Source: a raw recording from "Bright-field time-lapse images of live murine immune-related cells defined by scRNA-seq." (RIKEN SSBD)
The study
Single live mouse cells were filmed in bright field (Nikon Ti2-E, 20x objective), then isolated by an automated cell picker and profiled by single-cell RNA sequencing, which gave each cell its type. One set covers three cell lines (T cell, leukemia, hematopoietic progenitor); the other covers primary peripheral blood mononuclear cells (CD4+ T, CD8+ T and B cells).

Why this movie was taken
It is one of many recordings pairing a live cell's appearance with its sequenced type, and was not chosen for any event. It shows one primary CD8+ T cell; any other cell in view is of unknown type. There is no reporter: grey levels are optical contrast and depend on focus. One focal plane, 30 frames, 1 min apart, 0 to 29 min. The field is 32 x 32 µm (0.08 µm per pixel after 4x bicubic enlargement from 0.32 µm), with one fixed linear contrast and no frames dropped or averaged. The crop appears re-centred on the cell in each frame (inferred), so travel across the dish cannot be read from position. No treatment, stimulus or control is recorded; medium, temperature and substrate are unknown.

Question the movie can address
What do the cell's shape, outline and internal texture look like over 29 min, and do they change?

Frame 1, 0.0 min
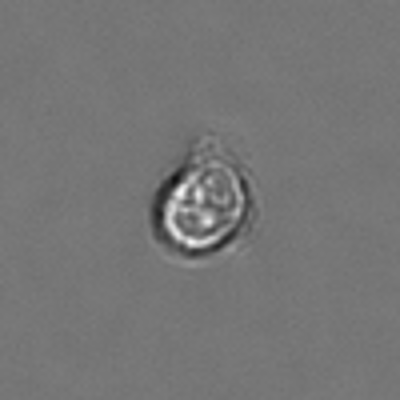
A circulating CD8+ T cell is a small cell built mostly of nucleus, with a thin cytoplasmic rim holding its mitochondria, centrosome and a few vesicles, and a cortex of actin and myosin beneath the membrane. In blood such cells are typically round and quiet. In other studies, chemokine or adhesion cues polarise them within minutes: actin polymerisation pushes out a front while myosin contracts the rear into a uropod. Contact with antigen would instead build a synapse, but no stimulus is recorded here, so the movie tests only how much this cell reshapes itself over 29 min.

The cell is intact and already asymmetric. Its compact, slightly oval body, about 7–8 µm across, has a sharp continuous border and carries a faint, low-contrast projection about 2 µm long at one end, with a still fainter fringe running from its base down one flank. The low contrast suggests thin cytoplasm largely free of organelles, so the projection could be a small actin-driven protrusion, a bleb or a trailing uropod; one frame cannot give its direction. Attached debris is possible too, but the adjoining fringe makes thin membrane more likely. The patchy interior probably combines chromatin clumps, nuclear folds and organelles beside the nucleus, though focus shapes this texture too. The cell shows no sign of division or gross membrane rupture.

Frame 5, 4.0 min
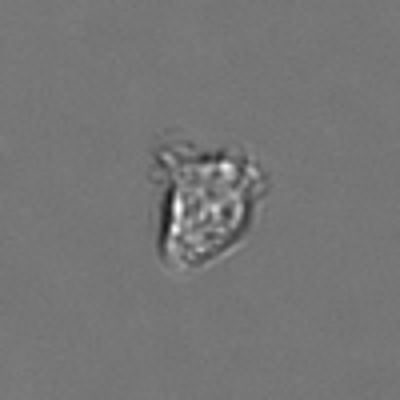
The CD8+ T cell is actively remodelling its cortex, rounding up and then polarising within about three minutes. By 1 min it has drawn into a nearly round body with a tiny nub on the opposite side, so the first projection was probably a short-lived protrusion, although cell rotation could have moved it. A very faint arc also lies about 2 µm beyond one flank, probably the edge of a thin membrane sheet. By 2 min the cell is about 10 µm long, with a broad, faint lobe at one end, on roughly the side where that arc lay, so this protrusion may already have started in the rounded cell. That end then widens and becomes irregular, and by 4 min it carries two short projections flanking a flatter edge, while the opposite end tapers.

Actin polymerisation probably drives these protrusions, with myosin squeezing the rest of the cortex; the rounded lobe could have begun as a bleb. The weaker border and more dispersed internal texture suggest that the cell flattened and its nucleus deformed, though a focus change could contribute. The ruffled end is plausibly the front, but re-centring hides any travel, and no trigger is recorded.

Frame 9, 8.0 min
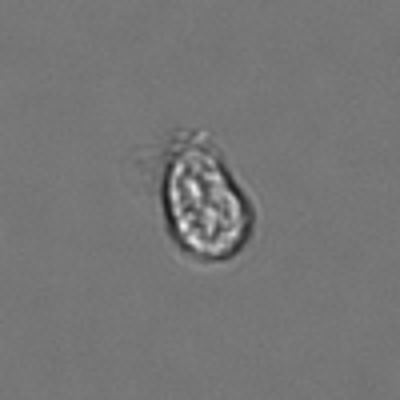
The CD8+ T cell repeatedly extends and retracts a front, a cycle typical of amoeboid lymphocytes. At 5 min it has gathered into a compact body with one narrow projection. By 6 min the body is rounder and a broad, pale, organelle-poor sheet spreads from a different side, probably an actin-rich lamella. By 7 min the body is about 13 µm long with a shallow waist, and a faint veil reaches a further 2–3 µm beyond one end. By 8 min the cell has shortened to an oval of about 9–10 µm, with small, faint projections at one end and a very faint veil on the adjoining flank.

Actin polymerisation probably drives each extension, and myosin contraction the shortening. The nucleus fills much of the cell, so it must probably deform to fit the elongated shape. The waist is not division, since one undivided body remains. The shifting protrusion site suggests an unstable polarity axis, though the whole cell may also be turning. This looks like motility, but re-centring still hides displacement.

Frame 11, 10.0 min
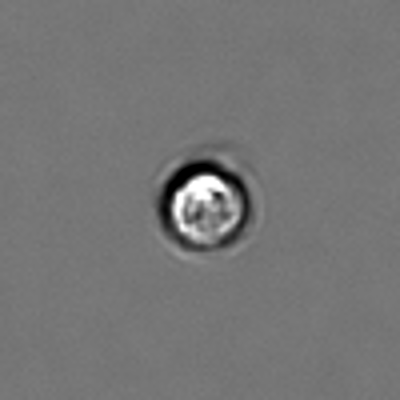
The CD8+ T cell has lost its polarity and pulled itself into a near-sphere, the most complete rounding since 1 min. Most of this takes under a minute: the oval of about 10 µm at 8 min is a disc of roughly 7–7.5 µm by 9 min, with its end projections gone and only a very faint veil beyond the border on a different side. By 10 min that veil is no longer distinct, but a soft, faint arc now lies beyond the border about a third of a turn away, outside a slight shoulder. Thin membrane therefore probably persists or re-forms while the body stays round, although the arc is blurred and may lie outside the focal plane.

Myosin tension in the cortex probably now outweighs actin-driven protrusion, perhaps helped by weakened adhesion. The footprint shrinks, so if volume is conserved the cell must become taller. A taller, more strongly refracting body fits the darker rim and brighter interior. Between 9 and 10 min, however, contrast rises with little change in size, so lifting or a focus shift probably contributes. This is probably a pause between protrusive cycles; blebbing or fragmentation that would suggest death is not visible, but only renewed protrusion would confirm a pause.

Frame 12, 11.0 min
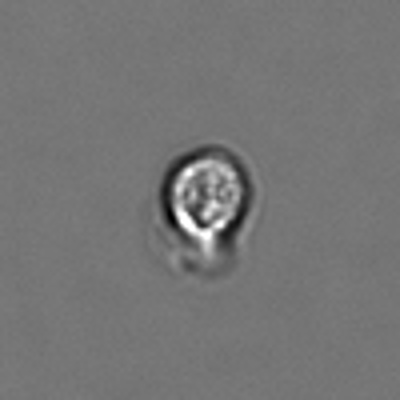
The CD8+ T cell has broken its symmetry again, which supports reading the rounding as a pause and argues against death. Within one minute the near-sphere puts out a faint, uneven-edged lobe about 3 µm long and 4–5 µm wide, roughly opposite the slight shoulder and faint arc seen at 10 min, so the cell is now about 10–11 µm long. The earlier arc therefore did not mark the side of the next protrusion, unless the cell turned. The body beside the lobe tapers but stays about 7 µm wide, and its coarse texture stops at the base of the lobe. The nucleus has therefore probably stayed behind while thin, organelle-poor cytoplasm moved out.

Local actin polymerisation probably drives this, though cortical pressure could have started it as a bleb. The bright streak running from the body into the lobe may be a thicker ridge of cytoplasm or light focused between its edges; it cannot be identified as a cytoskeletal bundle. The lobe could be a new front or a uropod left on the substrate, and with the crop re-centred, direction stays open. The weaker border fits some flattening or a focus shift.

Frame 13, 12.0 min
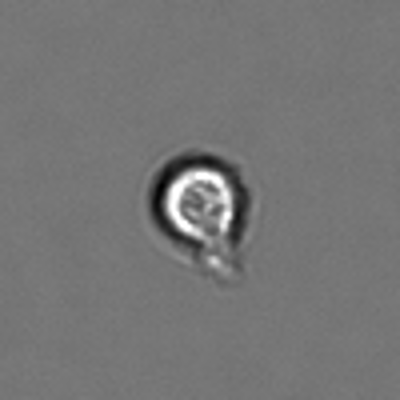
The CD8+ T cell is gathering its broad lobe into a narrow stalk while the body rounds up again, so this protrusion did not develop into a spreading front. Over one minute the lobe narrows from about 4–5 µm to 2–3 µm but stays roughly 3 µm long, and it now leaves the body at a slightly different angle. The body remains about 7–8 µm across, tapering into the stalk like a teardrop.

Myosin contraction probably narrows the lobe as actin assembly at its edges fades, perhaps with its tip still held to the substrate. This hand-mirror shape makes a uropod or retracting protrusion more likely than an advancing lamella, but direction remains hidden. The bright spot in the stalk could be an organelle or thicker cytoplasm; in other motile T cells, the centrosome and mitochondria lie behind the nucleus. The stronger rim fits a taller body, though focus could also contribute. The small bumps along one flank may mark weak cortical ruffling.

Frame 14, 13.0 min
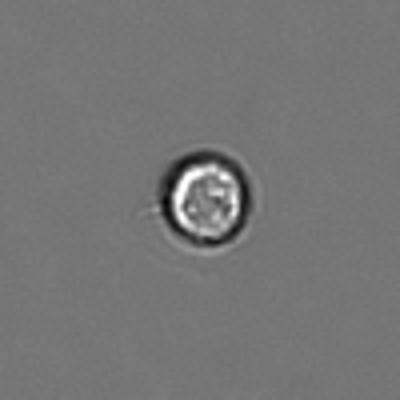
The CD8+ T cell has finished withdrawing its stalk and is nearly spherical again, so the protrusion begun at 11 min lasted only about two minutes. The body is now about 7 by 7.5 µm, with a smooth, closed border where the stalk left it. No detached piece is visible nearby, so the cell most likely reabsorbed the stalk, with myosin contraction and membrane tension drawing its cytoplasm in after adhesion was lost.

One hair-thin process, about 2 µm long, now projects from the flank roughly a quarter-turn from the old stalk. It is probably a retraction fibre or membrane tether, though it could be a new filopodium; if the cell turned, it could even be the stalk's remnant. A very faint arc 2–3 µm beyond another side may be the edge of a thin veil, but it is near the detection limit.

The interior pattern has rearranged, which fits cell turning or nuclear relaxation, or a different focal slice. This return to roundness, as at 1 and 9–10 min, supports repeated polarisation without a lasting front.

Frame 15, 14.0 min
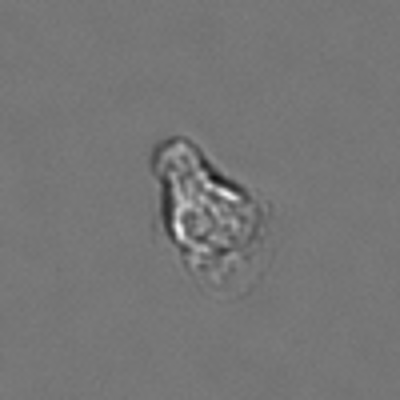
The CD8+ T cell has polarised again, now with two clearly different ends. Within a minute the 7–7.5 µm near-sphere has become about 13–14 µm long: a thin, faint veil fans 3–4 µm from the broad end, while the opposite end narrows to a rounded, textured knob 3–4 µm wide. This resembles a migrating T cell, with an actin-driven lamella in front, the nucleus probably in the wide middle, and a myosin-squeezed uropod behind. In other T cells the uropod carries mitochondria and the centrosome, which could explain the knob's texture, but direction of travel remains hidden.

The veil lies on roughly the same side as the faint arc at 13 min, so that arc was probably an early or persisting lamella, and the round cell may already have had a polarity bias. The patches in the veil could be ruffles or cytoplasm flowing in. The hair-thin process is no longer distinct. The weaker rim fits flattening, though focus may contribute.

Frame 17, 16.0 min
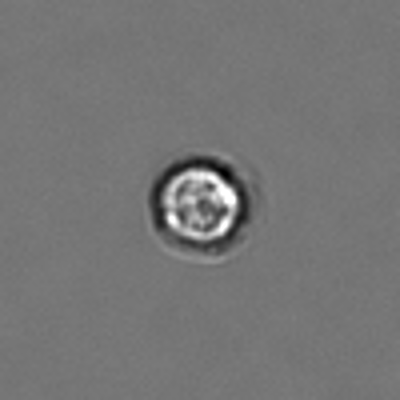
The CD8+ T cell has abandoned its two-ended shape, losing the front first and then the rear, and is a near-sphere again by 16 min. At 15 min the broad veil has shrunk to a faint remnant and a stiff-looking rod about 2.5 µm long, perhaps a folded ruffle or retraction fibre. The body is now a compact wedge, and the opposite knob, about 3 µm wide, is set off by a sharp neck. A minute later both the knob and rod are gone and the body is about 7.5–8 µm across.

Fading actin assembly probably let the veil collapse, while myosin narrowed the neck and then rounded the whole cortex. The knob was most likely reabsorbed, as no fragment is visible, but one could have been shed and drifted out of view or focus. A thin crescent on the former veil side may be residual lamella, though defocus could mimic it; a second, fainter one lies about a quarter-turn away on the flank, so membrane may be held out at more than one site. The strong rim again fits a taller or lifted cell. The uropod-like polarity seen at 14 min therefore lasted no more than about three minutes.

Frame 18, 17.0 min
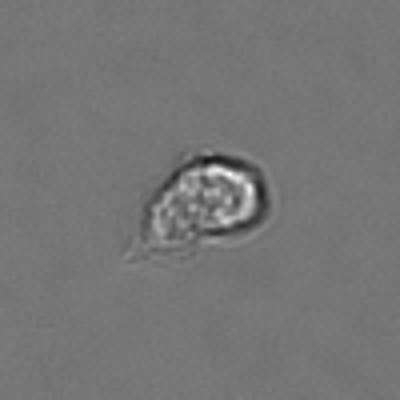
The CD8+ T cell has re-polarised straight out of its rounded state, so rounding at 16 min was again a pause. Within a minute the 8 µm near-sphere has become a teardrop about 11 µm long and 6–7 µm wide. Its narrower end carries a faint, uneven sheet and a pointed process about 2 µm long. The sheet partly overlaps the side of one crescent seen at 16 min but lies nearly opposite the fainter second one, so the remnants give little guide to where the cell protrudes next.

Actin polymerisation probably spreads the sheet; the point could be a filopodium, a ruffle fold or a retraction fibre. Coarse texture now reaches almost to the sheet's base, unlike at 11 min, so organelles and perhaps part of the nucleus have probably shifted into this end. The border is weak there but strong around the opposite, rounded end, which suggests local flattening more than a uniform focus change. The sheet makes this end a plausible front, but a trailing end still tethered to the substrate would look similar.

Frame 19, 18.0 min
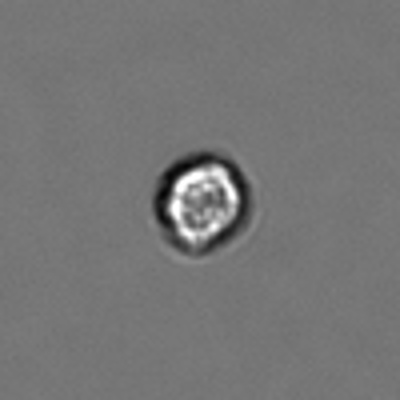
The CD8+ T cell has collapsed its new polarity within a minute, so the sheet-bearing end seen at 17 min lasted less than two minutes and never became a stable front. The teardrop has shortened from about 11 µm to a compact body of roughly 7.5 by 8.5 µm, and both the sheet and the pointed process are gone. No fibre or fragment remains in view, so the cell most likely reabsorbed them as actin assembly faded, adhesion let go and cortical myosin pulled the cytoplasm inward.

The rounding is incomplete: a blunt corner persists near the former sheet's base and may be the last of that end being drawn in, though a turned cell could look similar. The coarse texture is again confined to the centre, which fits the nucleus and organelles relaxing back from the narrow end. The very strong rim all around suggests a taller or partly lifted cell, with focus contributing. Round states at 13, 16 and 18 min now alternate with brief polarisation, as if protrusion keeps starting without lasting traction, but adhesion was not measured.

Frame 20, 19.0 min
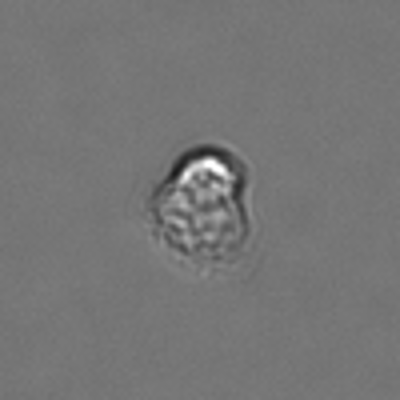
The CD8+ T cell has polarised again by flattening most of its body, while one end stays rounded. Within a minute the compact 7.5 by 8.5 µm body has become pear-shaped, about 9–10 µm long. A cap 5–6 µm wide keeps its strong rim, while the rest broadens to about 7.5 µm with a weak, uneven border and a faint fringe 1–1.5 µm beyond it. This contrast difference within one cell argues against a uniform focus shift, although tilting could contribute.

Actin-driven spreading probably widens the broad end, while myosin tension keeps the cap round, perhaps as an early uropod. Coarse texture fills the broad part, so the nucleus and organelles probably lie within it and flatten too; only the fringe looks like thin lamella. The broad end forms on the side of the blunt corner left at 18 min, so some polarity may survive rounding, unless the cell turned. Direction of travel remains hidden.

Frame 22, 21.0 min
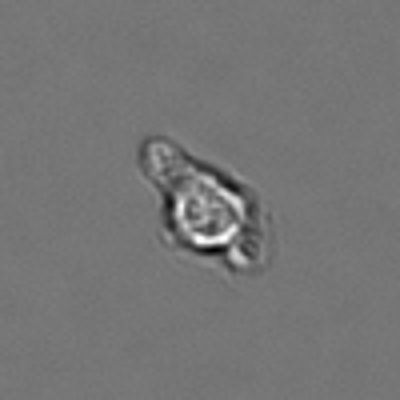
The CD8+ T cell first strengthens the polarity begun at 19 min, then squeezes into a long shape with a knob at one end. By 20 min it is about 11 µm long: the round cap has tapered and the opposite end carries a ragged, faint sheet about 2 µm deep, probably an actin-rich lamella. By 21 min it spans about 14 µm. The sheet has shrunk to a faint fringe with a bright bead and folds, the central body is rounder and strongly rimmed, and a textured knob 3–4 µm long extends from the other end.

Myosin contraction probably rounds the body and pushes cytoplasm and organelles into the knob, while the front collapses into ruffles; the bead could also be a small bleb. The layout resembles 14–15 min, favouring a uropod, but the knob's weak rim also fits a new, thinner protrusion. From 20 to 21 min the sheet's position swings by roughly 40° while the long axis of the whole cell turns only about 10–20°. The front may therefore have slid round the end as well as turning with the cell, yet a sheet-bearing end persists across three frames.

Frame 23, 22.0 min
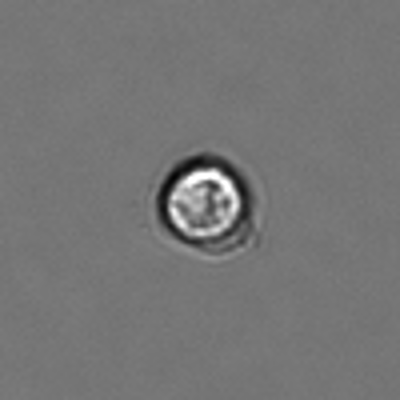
The CD8+ T cell has drawn in its knob and rounded up within a minute, again keeping a trace of polarity. The 14 µm shape has become a near-sphere about 7–7.5 µm across, with a smooth border where the knob stood and no fragment in view, so cortical myosin tension probably returned the knob's cytoplasm and organelles to the body, though a shed piece could have left view or focus.

A thin, low-contrast crescent extends 1–1.5 µm beyond the body on the side that held the fringe and bead at 21 min. Its folded edge suggests residual lamella, now without a distinct bead. As at 15–16 min, a remnant on the front side seems to outlast the knob, here more distinctly, which modestly favours the knob being a uropod, although turning or residual adhesion could explain the crescent. The coarse texture is again confined to the centre, as the nucleus probably relaxes. The very strong rim fits a taller or lifted cell, with focus contributing.

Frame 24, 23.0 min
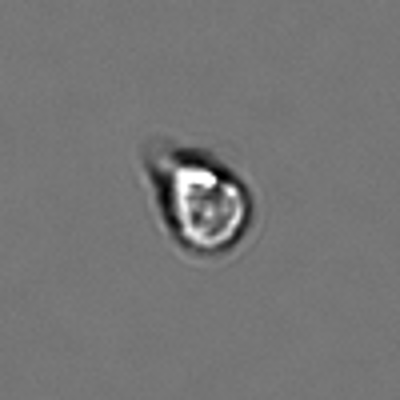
The CD8+ T cell has broken symmetry at the end opposite its residual lamella, so the trace of polarity at 22 min did not regrow into a front on that side. Within a minute the crescent is gone, leaving a smooth, rounded end, and the 7–7.5 µm near-sphere has become a teardrop about 11 µm long. Its tapered end carries a faint, soft-edged lobe 2–2.5 µm long, roughly where the knob stood at 21 min.

The old knob site may have kept weak adhesion or a softer cortex, letting myosin-driven pressure push cytoplasm out there. The lobe could therefore be a re-extended uropod, a bleb or a new actin-driven front; its blur may mean it lies outside the focal plane. This weakens the uropod reading of the knob without excluding it, and the cell could also have turned.

Coarse texture sits toward the rounded end, so the nucleus probably stayed behind. The bright, texture-free wedge at the lobe's base may be thick, organelle-poor cytoplasm, but a tapered body can also focus light there.

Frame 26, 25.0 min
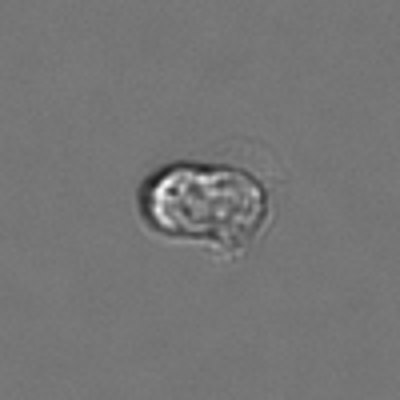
The CD8+ T cell has withdrawn its lobe and spread again from a broad front, this time with two protrusions at one end. By 24 min the lobe is gone and the body is a compact dome, about 7 by 8 µm. Its rim stays strong around the former lobe site but fades on the roughly opposite side, where a ragged fringe of 1–1.5 µm appears, close to the residual lamella's side at 22 min. This partly restores the reading of the 23 min lobe as a retracting rear, unless the cell turned.

By 25 min the body is about 10 by 6 µm, with a strongly rimmed, rounded end. The other end carries a very faint veil 2–3 µm deep and, on the opposite flank, a short ruffled protrusion. Actin assembly probably drives both, perhaps as competing fronts. Coarse texture fills the body, so the nucleus has probably flattened and stretched with it. The shallow notch may mark local cortical contraction; undivided texture argues against division.

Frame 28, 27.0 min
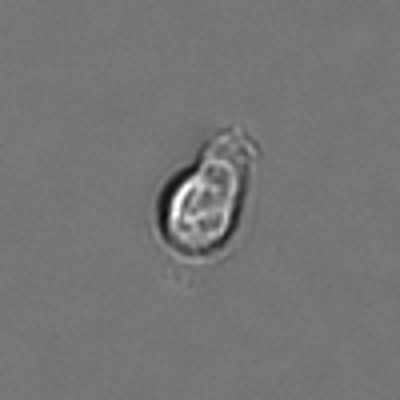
The CD8+ T cell has stretched out and then pulled most of its bulk to the end opposite its former front. By 26 min it is bent and about 13–14 µm long, with a broad end 5–6 µm wide that bears a small point and a faint veil, a waist about 4 µm across, and a narrower rounded end. Coarse texture runs through the waist, so the nucleus was probably squeezed there, perhaps by a contractile cortical ring, although organelles alone could fill it.

By 27 min the narrow end has swollen into a strongly rimmed body about 6 µm wide, while the broad end has shrunk to a thin, crumpled lobe about 3 µm long. Myosin-driven contraction probably moved the nucleus and cytoplasm back as the front collapsed into ruffles. The lobe now resembles a retracting tail, showing again that a sheet-bearing end need not remain a front; the cell could also have turned.

A faint patch lies about 2 µm beyond the rounded end, perhaps a new veil, retracted membrane or debris.

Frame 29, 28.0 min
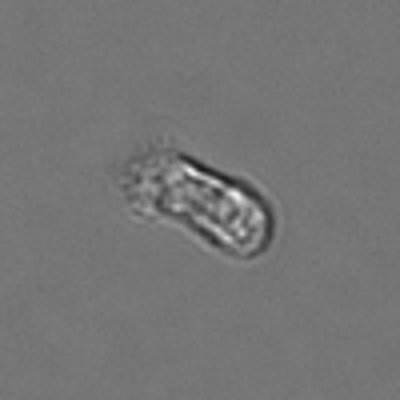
The CD8+ T cell has re-polarised into an elongated, two-ended form without a near-sphere in either frame, though one could have passed unseen between them. Within a minute the crumpled lobe is no longer recognisable at its old site, and the cell is about 14 µm long. One end has a smooth, strongly rimmed cap about 5 µm wide, and the other a weakly bordered sheet about 4 µm deep and 6 µm wide.

Actin assembly probably spreads the sheet, while myosin tension keeps the sides and cap tight. The mottled sheet and its faint, roughly 1 µm spikes fit ruffles with short filopodia or retraction fibres. Coarse texture runs along the narrow body, so the nucleus has probably stretched with it.

The sheet lies roughly a quarter-turn from the 27 min lobe, so it is either a new front or the old lobe re-expanded on a turned cell. The faint patch near the rounded end is no longer visible, and its identity remains unresolved. Direction of travel stays hidden.

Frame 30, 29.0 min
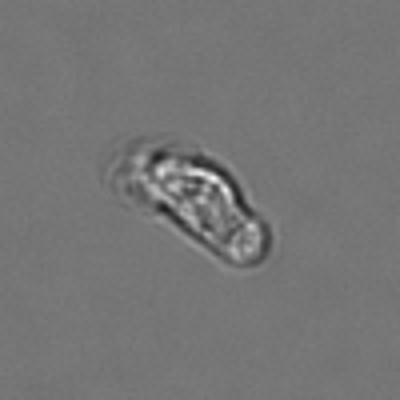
The CD8+ T cell keeps its polarity this time and develops a more typical migratory layout. Its axis barely turns, and it remains about 14–15 µm long. The widest part of the body, about 6 µm across, has shifted toward the sheet, while the opposite cap has narrowed to a textured knob about 4 µm wide behind a one-sided indentation. Myosin contraction at the rear has probably squeezed the nucleus and cytoplasm forward, leaving organelles in a uropod-like knob. The opposite happened at 26–27 min, when bulk moved away from the sheet, so this favours a front here, though travel remains hidden. The sheet is shallower, about 3 µm, and its spikes have given way to faint, smoother arcs, perhaps a renewed lamella edge or folded ruffles; defocus could contribute.

Over 29 min, this living cell repeatedly rounded and repolarised, often within a minute, without dividing or showing signs of death. Whether this polarity would last, and what drives the cycling, cannot be determined here.

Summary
The CD8+ T cell is a nucleus-dominated cell whose actin-myosin cortex repeatedly broke symmetry and rounded up again over 29 min. Actin polymerisation probably pushes out thin, organelle-poor sheets, while myosin tension narrows the rear and restores roundness; neither protein was imaged. The cell began compact, with one small projection, and polarised at 2–4 min. At 7 min its body stretched to about 13 µm, with a veil 2–3 µm beyond, then became nearly spherical by 9–10 min. A lobe formed at 11 min, narrowed to a stalk at 12 min and was gone by 13 min. Two-ended or teardrop shapes at 14, 17 and 20–21 min alternated with rounder states at 16, 18 and 22 min. After another lobe at 23 min, it spread, bent and shifted its bulk at 25–27 min. At 28–29 min it kept one axis, with a sheet opposite a uropod-like knob. It neither divided nor showed clear signs of death.

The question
The movie clearly shows that shape and outline change. The cell ranged from near-spheres about 7–8 µm across (1, 9–10, 13, 16, 22 min) to forms about 13–16 µm long including their veils (7, 14, 21, 26, 28–29 min). Its border alternated between smooth and bearing lobes, sheets or fine processes (12, 17, 23, 29 min), and even some round cells kept a faint arc or crescent of probable membrane (1, 10, 16, 22 min). Internal texture is answered only partly: coarse patches were central in round cells and extended along stretched ones, which fits nuclear deformation and organelle movement, but focus, height and turning also alter them. The movie does not show travel direction or cause. Nor does it show what is typical: this cell was clearly elongated (length over 1.4 times width) in 14 of 30 frames, but of two other CD8+ T cells recorded in the same way, one from the same plate was elongated in 26 and one from another plate in 1.

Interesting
1. Rounding often reversed within a minute. This could reflect an excitable actin-myosin cortex, weak adhesion or weak microtubule support: a T cell line with disrupted microtubules also formed only transient uropod-like protrusions, through RhoA/ROCK (PMC2808253). The reversals are certain, the cause is not, and one-minute sampling may miss faster cycles. Film every few seconds on ICAM-1 versus non-adhesive surfaces, with and without Arp2/3 or ROCK inhibition.

2. Membrane remnants on the rounded cell do not reliably mark the next protrusion. The new sheet or lobe arose near the remnant at 1–2, 13–14 and 18–19 min, roughly opposite it at 10–11 and 22–23 min, and at 16–17 min nearer one of two remnants and opposite the other. An axis may survive rounding while front and rear swap, but confidence is low: there are few cases and the cell may turn. Track F-actin and the centrosome in 3D, then compare successive sites with chance.

3. Coarse texture stayed out of the lobes at 11 and 23 min but nearly reached the sheet at 17 min. Pressure-driven blebs or tails and actin-driven spreading may therefore move the nucleus differently. Confidence is low: both lobes were soft-edged, so defocus could hide their texture. Image nucleus, membrane and F-actin together: an early bleb should lack cortical actin, whereas a lamella should be actin-rich.

